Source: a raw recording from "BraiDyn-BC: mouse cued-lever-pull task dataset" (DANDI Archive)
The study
Water-restricted, head-fixed mice expressing GCaMP6s in excitatory neurons learned over 15 sessions to pull a lever after a tone for water while the dorsal cortex was imaged. The same mice were also imaged at rest and, after training, under anaesthesia with sensory stimuli. The collection was made to relate cortex-wide activity to movement and to behavioural change during learning.

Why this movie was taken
It is one awake resting-state recording, before the first training day, of female VGluT1-Cre::Ai162 mouse VG1-GC#66 (131 days old). No tones or rewards; the lever is free to pull. Wide-field view through intact skull: olfactory bulbs top, visual cortex bottom, left hemisphere left. Left panel: blue-excited fluorescence, fixed contrast. Right panel: blue minus violet dF/F (brighter = more active; -5.3% to +31.4%), against each pixel's 25th percentile in this clip; some blood-flow signal remains on vessels. It shows population activity, not single cells. The clip is a 59.4 s excerpt, 199 frames about 0.3 s apart, each averaging 9 raw frames, so faster events are blurred. Scale not recorded. Logged: lever pull 24.0 s; licks 24.0, 55.4 s; load-sensor movement (2 s means, session average 1) 2.9 at 6-8 s, 1.4 at 22-24 s, 5.5 at 24-26 s, 1.4 at 40-42 s, otherwise 1.0 or less. The excerpt was not chosen for its content and may be uneventful.

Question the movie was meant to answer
Does cortical activity change during rest, where and when, and does any change coincide with the logged movements?

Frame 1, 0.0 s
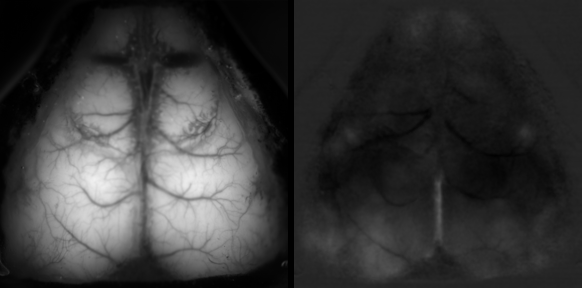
The dorsal cortex of this awake mouse lies under intact skull. Both hemispheres are visible, from the olfactory bulbs through frontal motor and somatosensory areas to visual cortex, with surface vessels draining toward the midline sinus. Its VGluT1-expressing excitatory neurons carry GCaMP6s, which brightens when spiking lets calcium in. Each patch therefore sums many cell bodies, dendrites and axons, smoothed by the sensor's slow decay. Resting cortex is known from other work to remain active: thalamic and callosal connections often co-activate matching areas in both hemispheres, and arousal and movement can recruit most of the dorsal cortex. With no tone or reward, this recording asks when such activity arises and whether it accompanies spontaneous movement.

At the start the cortex is mostly in a low-activity state, consistent with no elevated movement being logged. Frontal and central areas sit near their baseline, while posterior cortex is modestly more active, most clearly in left visual cortex. Small, weak foci in lateral cortex of both hemispheres, probably somatosensory, hint at paired activity. The bright posterior midline sinus and the dark veins most likely reflect residual blood volume or oxygenation signals, since vessels contain no GCaMP-expressing neurons. One frame cannot show whether the posterior activity is rising or fading.

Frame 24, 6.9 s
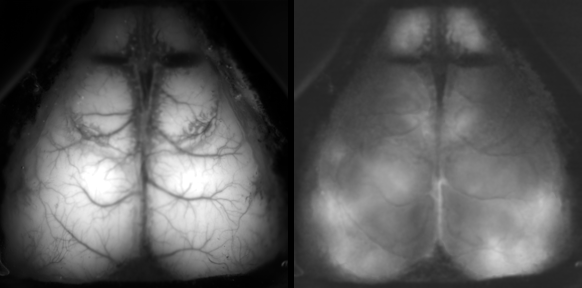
The cortex moves from small local events to a broad, bilateral activation by 6.9 s, within the 6-8 s bin of raised load-sensor movement. The rise from a near-baseline state at 5.7 s takes about a second and also shows in the raw fluorescence, which favours real calcium entry over slower blood flow. The olfactory bulbs, medial frontal cortex, central somatosensory areas and especially posterolateral and visual cortex are active, while lateral frontal cortex responds less. Motor commands, sensory feedback and arousal-related neuromodulation probably combine here; bulb activity might reflect sniffing. The 2 s bin cannot show whether cortex or movement came first.

Movement is not required for every event. The left visual activity collapses within 0.3 s and visual cortex on both sides is deeply low by 0.6 s, while the paired lateral foci and then retrosplenial cortex strengthen, the latter peaking near 0.9 s and again at 1.8 s. Left visual cortex reactivates alone at 1.5 s, right visual cortex follows at 2.1-2.4 s, and a weaker bilateral wave at 4.5 s recruits lateral and frontal cortex but spares central somatosensory areas, all without elevated logged movement.

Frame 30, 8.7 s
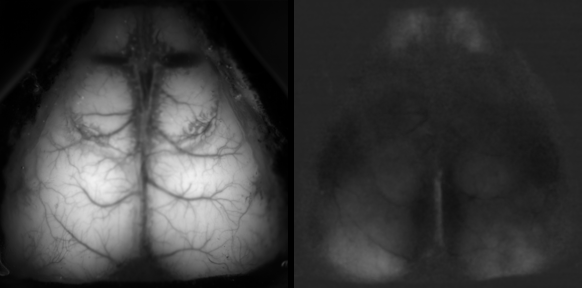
The broad activation peaks at about 7.2 s, then ends in a regional sequence. Frontal and anterolateral cortex quiet first, nearing baseline by 7.8 s, while paired central, probably somatosensory, territories and posterior cortex stay active. Left visual cortex reaches its strongest response at 8.1 s, after most other areas have declined, and only weak visual and olfactory bulb activity remains at 8.7 s. This suggests an initial shared drive, perhaps arousal or motor-related, followed by longer-lasting sensory or local recurrent activity. Visual input from self-motion is possible but not shown.

The collapse fits the return to low logged movement after 8 s, though 2 s bins cannot align the offsets. The visual signal's sharp fall from 8.1 to 8.4 s seems quick for GCaMP6s decay alone; embossed vessel edges around 7.8-8.1 s suggest slight tissue motion contributes. Lateral cortex and the strips beside the posterior sinus, probably retrosplenial, now sit darkest, reflecting reduced firing or delayed, incompletely corrected blood-volume changes.

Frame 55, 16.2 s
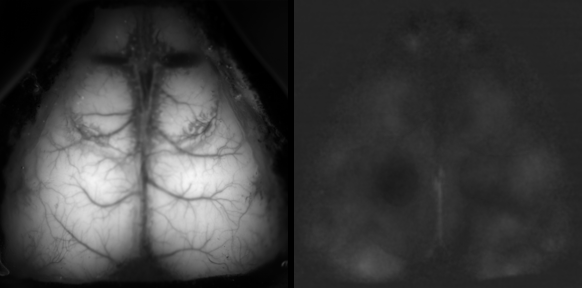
The cortex goes through another cycle of quiet, broad activation and regional shutdown, this time in two waves and with no elevated movement logged. Visual cortex, recently active, is low at 9.9 s and again at 11.1 s, with a brief return at 10.5 s. Frontal cortex on both sides and right lateral cortex activate first, at 11.7 s, while visual cortex stays at its baseline or below. By 12.6 s both hemispheres and the olfactory bulbs are active, most strongly in posterolateral cortex. An internal arousal fluctuation probably contributes, though whisking or sniffing could escape the load sensor.

After a lull at 13.2-13.5 s, in which central, probably somatosensory, areas drop out, retrosplenial cortex recovers by 13.8 s and a second, larger wave peaks at 14.1-14.4 s. Lateral, posterolateral and visual cortex lead it while the central areas lag and the bulbs stay quiet, so the two waves recruit different territories. Visual cortex on both sides outlasts the rest at 15.0 s. Late visual activity therefore recurs, but the central areas, which outlasted frontal cortex after the movement event, now quiet early, so the shutdown order is not fixed. By 16.2 s, only weak patches remain in visual, frontal and right lateral cortex, and the left central area is still low.

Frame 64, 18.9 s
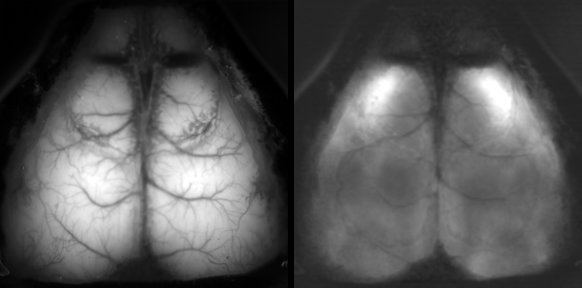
The cortex starts another broad activation, this time led most strongly by paired anterolateral frontal territories. After the lull at 16.8 s, posterior and posterolateral cortex rise modestly at 17.1 s. The olfactory bulbs light up at 17.4 s and are fading by 18.0 s, perhaps a sniff-related input. By then central and lateral cortex have sunk to their darkest, probably from reduced firing plus residual blood-volume or motion signals, while visual and retrosplenial cortex on both sides stay active.

Nearly all dorsal cortex then rises by 18.6 s. At 18.9 s the frontal foci reach about 30% above baseline, roughly three times the average over dorsal cortex, as visual activity eases and the low central areas partly fill in. The bulbs stay quiet, as in the wave at 14.4 s but unlike in the broad events at 6.9 and 12.6 s, so these events do not share one fixed pattern.

In other mouse studies, anterolateral motor cortex is linked to licking and movement planning (PMC10620095). No lick or elevated movement is logged here, so small orofacial movement or an internally generated motor-related state is only a guess.

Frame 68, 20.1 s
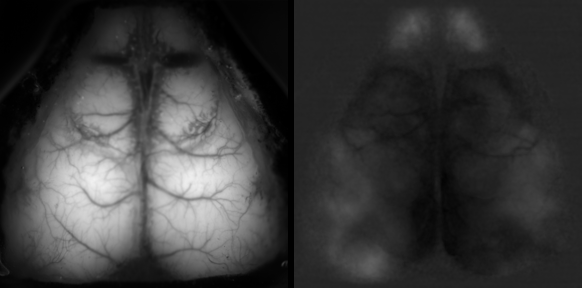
The frontally led activation collapses over about a second, from the front and midline outward, while the olfactory bulbs turn on. The paired anterolateral frontal territories, the strongest at 18.9 s, fade sharply by 19.2 s, just as the low central areas finish filling in, so probable somatosensory cortex joins late. By 19.8 s, frontal cortex is near baseline and the retrosplenial strips are darkening, while posterolateral cortex on both sides and left visual cortex hold on, remaining only weakly active at 20.1 s.

The bulbs brighten from 19.2 s and peak near 19.8 s, about 0.9 s after cortex, so they follow either a separate or a delayed drive, possibly sniffing, and the cortical decline is not simply a change in illumination. Raw cortical fluorescence also dims, supporting reduced calcium as excitatory firing stops. Most medial and frontal cortex then drops below its baseline; the violet reference signal falls 1-2% in frontal and retrosplenial cortex at the same time, so an imperfectly corrected rise in blood volume may deepen this trough. No elevated movement is logged, so this cycle, too, probably ends through internal dynamics or unlogged facial movement.

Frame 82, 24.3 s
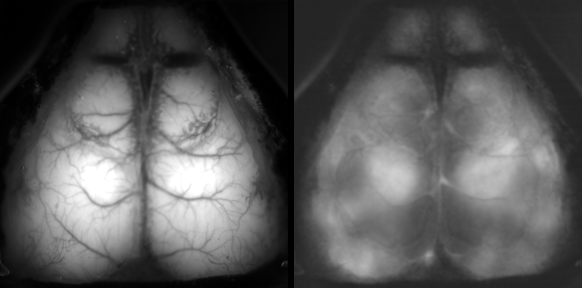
The cortex produces a strong, body-centred activation around the mouse's lever pull and lick at 24.0 s. It sits at baseline at 23.4 s, averages about 4% above it at 23.7 s, 8% at 24.0 s and 12% at 24.3 s, and raw fluorescence brightens too, supporting calcium entry. The rise thus appears already under way in the frame before the logged pull, so feedback from the pull alone probably cannot start it; motor preparation, arousal or movement too small to register may. In mice trained to pull a lever spontaneously, limb somatosensory cortex also carries much of the signal that precedes the pull (PMC9671502). Averaged over dorsal cortex, this response does not exceed the one at 7.2 s, but paired central territories, probably limb somatosensory cortex, dominate on both sides at 21-24%, slightly above their own level then. Lateral cortex, left visual cortex and the bulbs also rise. Bright midline vessel branches probably reflect motion or blood signals.

Before this, the cortex fell into a deep trough at 20.7 s, then recovered from retrosplenial and right visual cortex at 21.6 s to a bilateral wave at 22.2-22.5 s, overlapping mildly elevated logged movement. Retrosplenial cortex joins early at 21.6 and 23.7 s but lags when the central areas strengthen at 22.8 and 24.3 s, perhaps reflecting competition between internally and body-driven network states.

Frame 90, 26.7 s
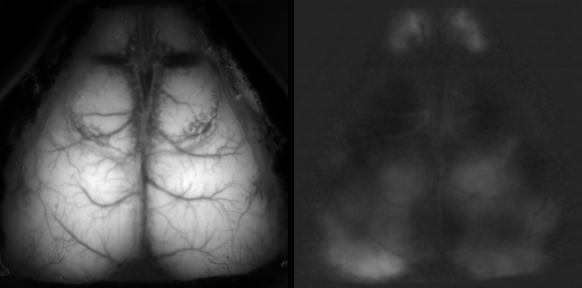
The cortex sustains its movement-related activation for almost two seconds, then shuts down from front to back. Probable limb somatosensory cortex peaks on both sides at 24.6 s with a smaller right anterolateral focus, just after the pull and lick, fitting sensory feedback added to motor drive. By 25.2 s frontal cortex is fading while posterolateral and left visual cortex strengthen, joined by right visual cortex at 25.5-25.8 s. Somatosensory cortex also outlasted frontal cortex after the 6-8 s movement, so ongoing body input may prolong its firing.

The olfactory bulbs brighten strongly from 25.2 s and remain active as cortex falls, again suggesting separate drive, perhaps sniffing after the lick. Retrosplenial cortex stays low throughout, consistent with the proposed competition, though blood near the sinus could deepen this.

Most activity collapses between 25.8 and 26.4 s, as logged movement drops after 26 s, and raw fluorescence dims too. Left visual cortex, the bulbs and faint somatosensory patches remain at 26.7 s.

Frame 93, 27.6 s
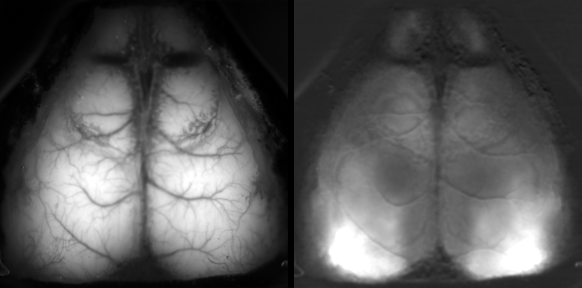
Visual and adjoining posterolateral cortex on both sides fire in an abrupt burst at 27.6 s, after the movement-related activity has run down. The somatosensory patches fade by 27.0 s and the bulbs by 27.3 s; left visual cortex rebounds briefly at 27.0 s but is weakening again at 27.3 s, when retrosplenial cortex is darkest. Within one further frame, activity rises across the dorsal cortex, reaching about 30% or more above baseline in visual cortex, with raw fluorescence also brighter. Such synchrony suggests a shared thalamic or arousal drive, probably with added visual input. Central somatosensory cortex, dominant at the lever pull, now reaches only about 7%, fitting the lack of elevated logged movement and arguing against strong limb feedback, though facial movement could be missed.

The regional pattern and dark vessels against brighter tissue support neuronal calcium. The area outside the cortex brightens no more than scattered cortical fluorescence would explain, so a change in illumination is unlikely. Embossed bone edges mark a very small tissue shift, which could sharpen edges but not produce the broad rise. A real light reaching the eyes could itself excite visual cortex, but none is logged.

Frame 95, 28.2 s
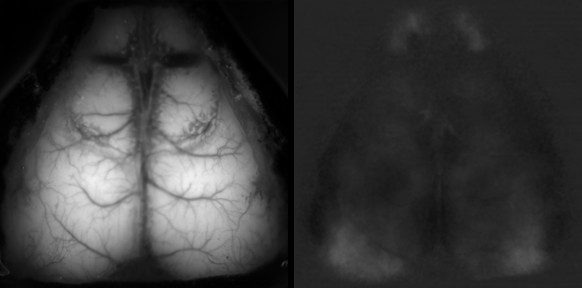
The visual burst is brief: excitatory firing across dorsal cortex appears to stop almost as abruptly as it began. By 27.9 s visual and posterolateral cortex have dropped well below their peak and frontal cortex is close to baseline. By 28.2 s only weak activity remains in visual cortex on both sides. Central somatosensory cortex never catches up, unlike at 19.2 s, which further weakens the case for strong limb feedback. No elevated movement is logged.

The olfactory bulbs strengthen slightly at 27.9 s as cortex falls, then weaken but persist, fitting a separate or slightly delayed drive, possibly sniff-related.

Raw cortical fluorescence dims too, so reduced calcium probably contributes. But losing most of so large a visual signal in 0.6 s is fast for GCaMP6s. The violet reference signal in visual cortex falls by a few percent by 28.2 s, as expected if local blood volume rises after the burst, so imperfect correction may hasten the fall. Retrosplenial cortex returns to its trough, perhaps deepened in the same way.

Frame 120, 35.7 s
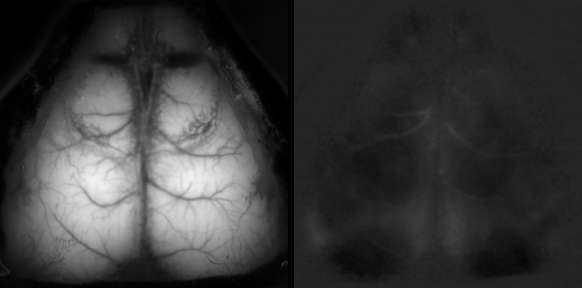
The cortex settles into weaker activity that shifts between frontal, somatosensory, retrosplenial and visual territories with no elevated movement logged. Between 28.8 and 29.7 s visual and posterolateral cortex lie below baseline while frontal, central and retrosplenial areas are at times slightly active; reduced firing and a blood-volume rise after the burst may both contribute. At 30.0-30.6 s a modest activation includes frontal, lateral and probable somatosensory cortex, the last strongest on the left, with weak bulb activity.

Retrosplenial cortex and a right visual patch join left central cortex at 31.5-31.8 s. The largest event of this stretch follows at 32.4-32.7 s, a bilateral wave led by anterolateral frontal cortex at about 10%, with lateral, retrosplenial and then left central cortex active too. Focus then moves back: left visual cortex peaks at 33.3 s beside active retrosplenial cortex and returns at 34.5 s, and retrosplenial cortex is strongest at 34.8-35.4 s as the central areas fall to baseline. By 35.7 s visual cortex has dropped into a trough and only faint retrosplenial activity remains.

Retrosplenial cortex stands out once somatosensory cortex is low, supporting the proposed competition, but it also joins the 32.4 s wave, so the opposition is relative. The bright central vessels probably reflect residual blood signal.

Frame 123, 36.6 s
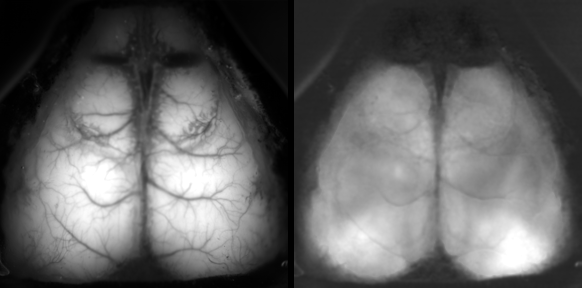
The cortex fires a second abrupt, near-synchronous burst, again strongest in visual cortex, with the right side leading, but now almost as strong everywhere else. Weak activity precedes it: at 36.0 s visual cortex climbs out of its trough while retrosplenial cortex is already active and small foci appear in medial frontal, lateral and left central, probably somatosensory, cortex. Most foci fade by 36.3 s, so they may be a failed or partial recruitment rather than a steady build-up. Dorsal cortex then jumps within one frame to an average of about 17% above baseline by 36.6 s, larger than the 12% around the lever pull and the 14% at 7.2 s, with raw fluorescence brighter too. Retrosplenial cortex reaches about 20% and left central cortex matches it; right central and lateral cortex are weakest. No elevated movement is logged, so the size of an event does not depend on body movement.

A shared thalamic or arousal drive, perhaps with visual input, remains likely. The olfactory bulbs stay below baseline and vessels remain dark, arguing against a uniform light change and supporting neuronal calcium; the slight lightening outside the cortex matches scattered cortical fluorescence.

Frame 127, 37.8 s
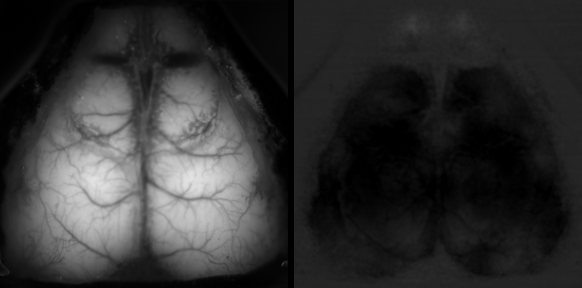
The cortex holds its burst slightly longer than the one at 27.6 s, then shuts down across both hemispheres into one of its deepest troughs. Visual activity eases first on the left, while frontal and central activity still rise a little at 36.9 s and right visual cortex stays near its peak. By 37.2 s, as everything falls, paired central and lateral foci, probably somatosensory, stand out from their neighbours with no elevated movement logged, so this pattern alone does not prove limb feedback; whisker or facial input is possible. Right visual cortex, not somatosensory cortex, lasts longest and is alone still weakly active at 37.5 s.

The olfactory bulbs climb from 36.9 s, peak near 37.5 s and fade by 37.8 s, about 0.9 s behind cortex and possibly sniff-related.

Raw cortical fluorescence dims, fitting a widespread stop in excitatory firing. The fall from 36.9 to 37.5 s is fast for GCaMP6s. The violet reference signal drops by about 2-6% from 37.5 to 37.8 s, as expected if blood volume rises after the burst, so imperfect correction may hasten the fall and deepen the trough. Right visual and anterolateral frontal cortex are least depressed.

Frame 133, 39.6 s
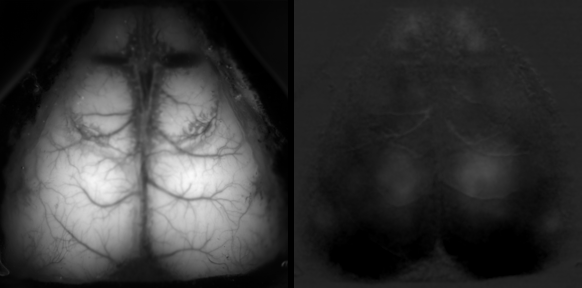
The cortex leaves its trough through body-related areas, while visual cortex stays out of the event. After a faint right lateral focus at 38.1 s, paired central territories, probably limb somatosensory cortex, rise with lateral, possibly face or whisker, foci and weaker frontal activity at 38.4 s, peaking at 38.7 s. The olfactory bulbs now rise and fall almost with cortex, so their drive is not always out of step. Rodents often couple sniffing with whisking, which might link these areas here, but neither is measured.

The lateral and left central activity fades first. At 39.3 s retrosplenial and visual cortex sink to a deep trough, and by 39.6 s the central foci recover, stronger on the right. This again fits competition between body-driven and internal states, though bright central vessels suggest blood-volume or motion signals exaggerate the contrast. Logged movement is not elevated until the 40-42 s bin, so small unlogged movement or preparatory activity is possible.

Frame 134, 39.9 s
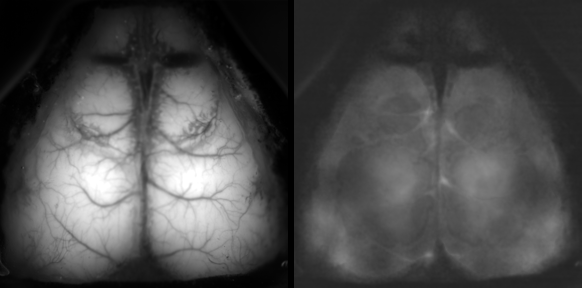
Cortex switches within one frame from a local, body-related state to a broad bilateral activation, with raw fluorescence also brighter, supporting calcium entry. The paired central, probably limb somatosensory, foci were already recovering at 39.6 s and now strengthen on both sides, the left nearly catching up with the right. Posterolateral margins on both sides, faint before, become equally prominent, and visual cortex is lifted out of its trough without leading as it did at 27.6 and 36.6 s. The zone between the central foci and these margins lags, as do the retrosplenial strips, though these rise too, so any competition with body-driven states is only relative. The olfactory bulbs barely change, which argues against a uniform light change.

The event falls at the edge of the mildly raised 40-42 s movement bin, so motor or arousal drive at movement onset is plausible, but the order cannot be resolved. Bright vessel junctions along the midline suggest motion or blood signals add to this very fast rise.

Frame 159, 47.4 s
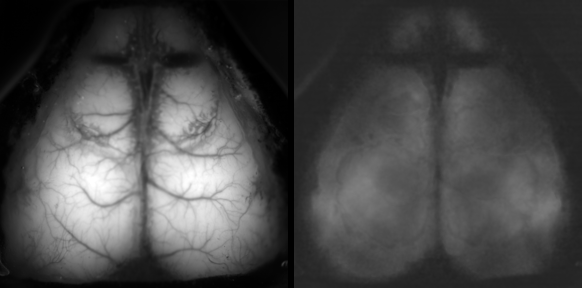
The cortex first completes the body-related burst, then passes activity between distinct paired networks and returns to a broad bilateral activation at 47.4 s. Probable limb somatosensory cortex peaks at 40.2 s and right visual cortex at 40.5 s, with the olfactory bulbs brightest at 40.8 s and retrosplenial cortex low, within the mildly raised 40-42 s movement bin. At 41.1 s mainly right visual cortex, weak central areas and the bulbs remain. By 42.3-42.6 s anterolateral frontal cortex dominates on both sides, as at 18.9 s, but now with most posterior cortex low. Its recurrence without a logged lick suggests a motor network that can engage internally or with small unlogged orofacial movement.

Lateral somatosensory cortex, possibly whisker or face, leads weakly at 43.8 s while visual and retrosplenial areas sink into a trough. By 44.4 s left visual and retrosplenial cortex have taken over, lateral and frontal cortex return at 45.6 s, and left visual and retrosplenial cortex again stand out at 46.2 s. This alternation supports the proposed competition, but retrosplenial cortex also joins at 47.4 s, when lateral and posterolateral cortex lead a widespread rise, with brighter raw fluorescence and weakly active bulbs. No elevated movement is logged after 42 s, so shared arousal or whisking and sniffing are possible drives.

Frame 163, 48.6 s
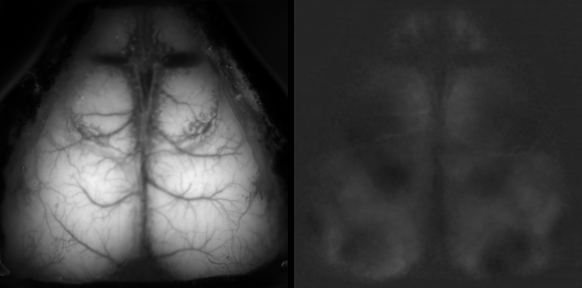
The cortex fires a third abrupt burst, related to those at 27.6 and 36.6 s and again with no elevated movement logged. The broad rise at 47.4 s first sags, leaving lateral and posterolateral cortex most active at 47.7 s while visual cortex is weak. By 48.0 s nearly all dorsal cortex activates, averaging about 15% above baseline, led by posterolateral and visual cortex on both sides but with medial frontal cortex close behind. Left central, probably limb somatosensory, cortex lags most, arguing against strong limb feedback. The recurrence favours an internally generated thalamic or arousal drive; light outside the cortex rises only as scattered fluorescence would, so an illumination change is unlikely.

The burst separates visual territories: their cores, probably primary visual cortex, are already less active than the surrounding belt, perhaps higher visual areas, at the 48.0 s peak, and both then fall together. By 48.6 s these cores and left central cortex are lowest, while the belt, medial frontal cortex and bulbs remain weakly active. The violet reference signal barely changes here, so this fall mainly reflects falling calcium rather than rising blood volume. The bulbs hold steady at 48.0 s and rise slightly at 48.3 s as cortex declines, suggesting partly separate or delayed input.

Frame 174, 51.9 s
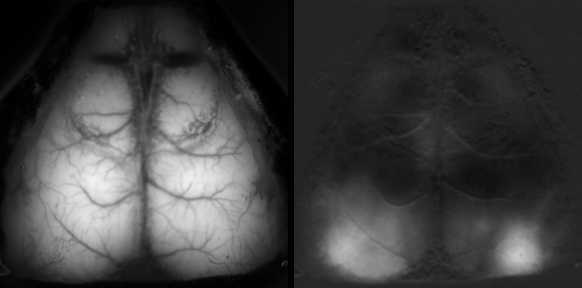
Visual cortex on both sides fires twice in about two and a half seconds, with body-related networks active in between. After the cortex-wide burst, nearly all dorsal cortex sinks to a deep trough at 49.2 s, probably reduced firing, since the violet reference signal changes little and so gives no sign of a large blood-volume rise. Within one frame, at 49.5 s, visual cortex leaps from this floor to about 27% on the left and 18% on the right, with retrosplenial cortex joining at 6-9%, while frontal and central, probably limb somatosensory, areas stay near or below baseline. It is still strong at 49.8 s. Activity then passes by 50.4 s to frontal and lateral cortex, possibly whisker or face territory, and at 50.7 s central cortex and the olfactory bulbs join.

Visual and retrosplenial cortex drop to troughs by 51.3-51.6 s, then visual cortex reactivates at 51.9 s, still broad on the left but a compact focus on the right. The first of these events stays posterior, unlike the earlier bursts, favouring visual thalamic or local recurrent drive over global arousal. Eye movement or visual input is possible, but neither is measured, and logged movement is not elevated. Retrosplenial cortex joins less at 51.9 s, so its coupling to visual cortex is loose. Embossed edges mark small tissue motion that may sharpen these swings.

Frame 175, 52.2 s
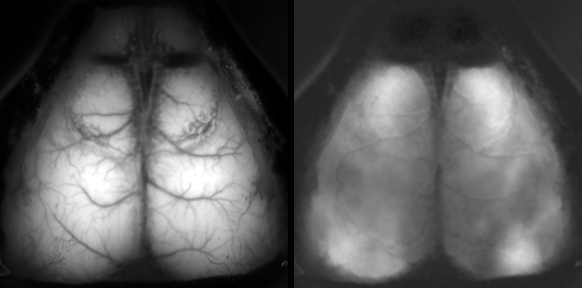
Frontal motor cortex on both sides joins the visual activity within one frame, turning a posterior event into a cortex-wide activation. The anterolateral frontal territories, near baseline at 51.9 s, are now as active as visual cortex at 22-26%, with the right one strongest and sparing its more medial part. Both visual foci persist, while central, probably limb somatosensory, and retrosplenial areas rise less. This bilateral frontal recruitment resembles 18.9 s, but here it arrives with visual activity still strong, so the two ends of the cortex can be engaged together. A shared thalamic or arousal drive is likely; an orofacial motor state is a guess, since no lick or elevated movement is logged.

Raw fluorescence brightens and the olfactory bulbs fall below baseline, favouring cortical calcium over a uniform light change; the slightly lighter surround is what scattered cortical fluorescence would give. A visual event can therefore stay posterior, as at 49.5 s, or lead directly into global recruitment.

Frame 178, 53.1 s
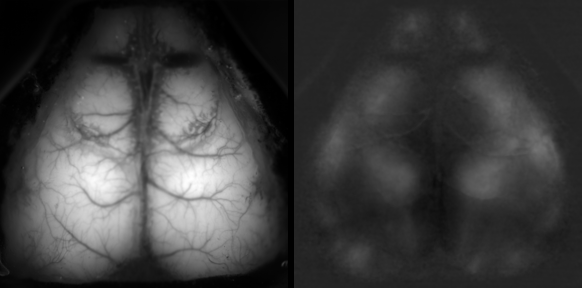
The cortex carries this event forward from visual to frontal motor to somatosensory areas before shutting down. At 52.5 s anterolateral frontal cortex peaks, strongest on the right, while visual cortex is already falling. Paired central territories, probably limb somatosensory cortex, rise late together with lateral, possibly whisker or face, cortex. As everything declines by 53.1 s, the central areas keep the largest share of their peak, 40-45%, and stand beside right lateral cortex and the remaining frontal strips, with a small left visual focus. Thalamic or corticocortical spread could produce this order, as could staggered decay after a shared drive.

Somatosensory cortex persists without elevated logged movement, so limb feedback is not required. Retrosplenial and medial frontal cortex darken most, fitting the proposed competition. The olfactory bulbs recover as cortex falls, again suggesting separate or delayed, possibly sniff-related input. Raw fluorescence dims too, and the surround darkens with it as scattered cortical light would, so the decline mainly reflects falling calcium.

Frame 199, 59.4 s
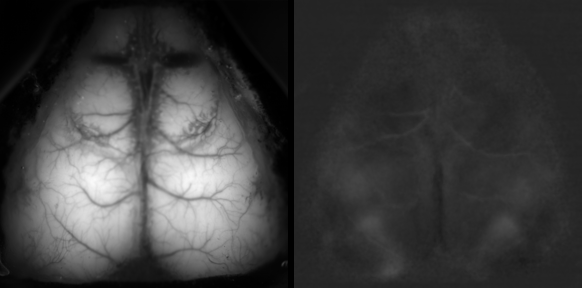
The cortex ends the excerpt in patchy activity that shifts between regions. At 54.0 s, probable limb somatosensory cortex persists faintly while retrosplenial cortex reaches a deep trough and the olfactory bulbs brighten, again out of step. At 54.9 s lateral, possibly whisker or face, cortex and medial frontal foci lead on both sides, with the central areas low.

The lick at 55.4 s brings no cortex-wide surge like that at 24.0 s. Cortex is near baseline at 55.5 s, and at 55.8 s a strong but local response appears: right visual cortex reaches about 18%, far above the left, with paired anterolateral frontal cortex and retrosplenial cortex at 4-7% and central somatosensory cortex low. Averaged over dorsal cortex this is about 3%, against 12% at the pull, and the one-sided visual focus points to vision or eye movement rather than licking. The earlier surge therefore probably reflected the pull and body movement more than the lick. Anterolateral frontal cortex then dominates at 56.7 s at about 12%, after asymmetric patches at 56.4 s show that callosal coupling does not enforce matched activity, and it returns at 57.9 s with left visual cortex. An orofacial motor state is possible, but frontal activity of this kind has also come without licks. Weak paired foci in or near visual cortex remain at 59.4 s.

Overall, movement accompanies strong activations, but similar widespread bursts recur without logged movement, pointing to internal or unmeasured facial drive.

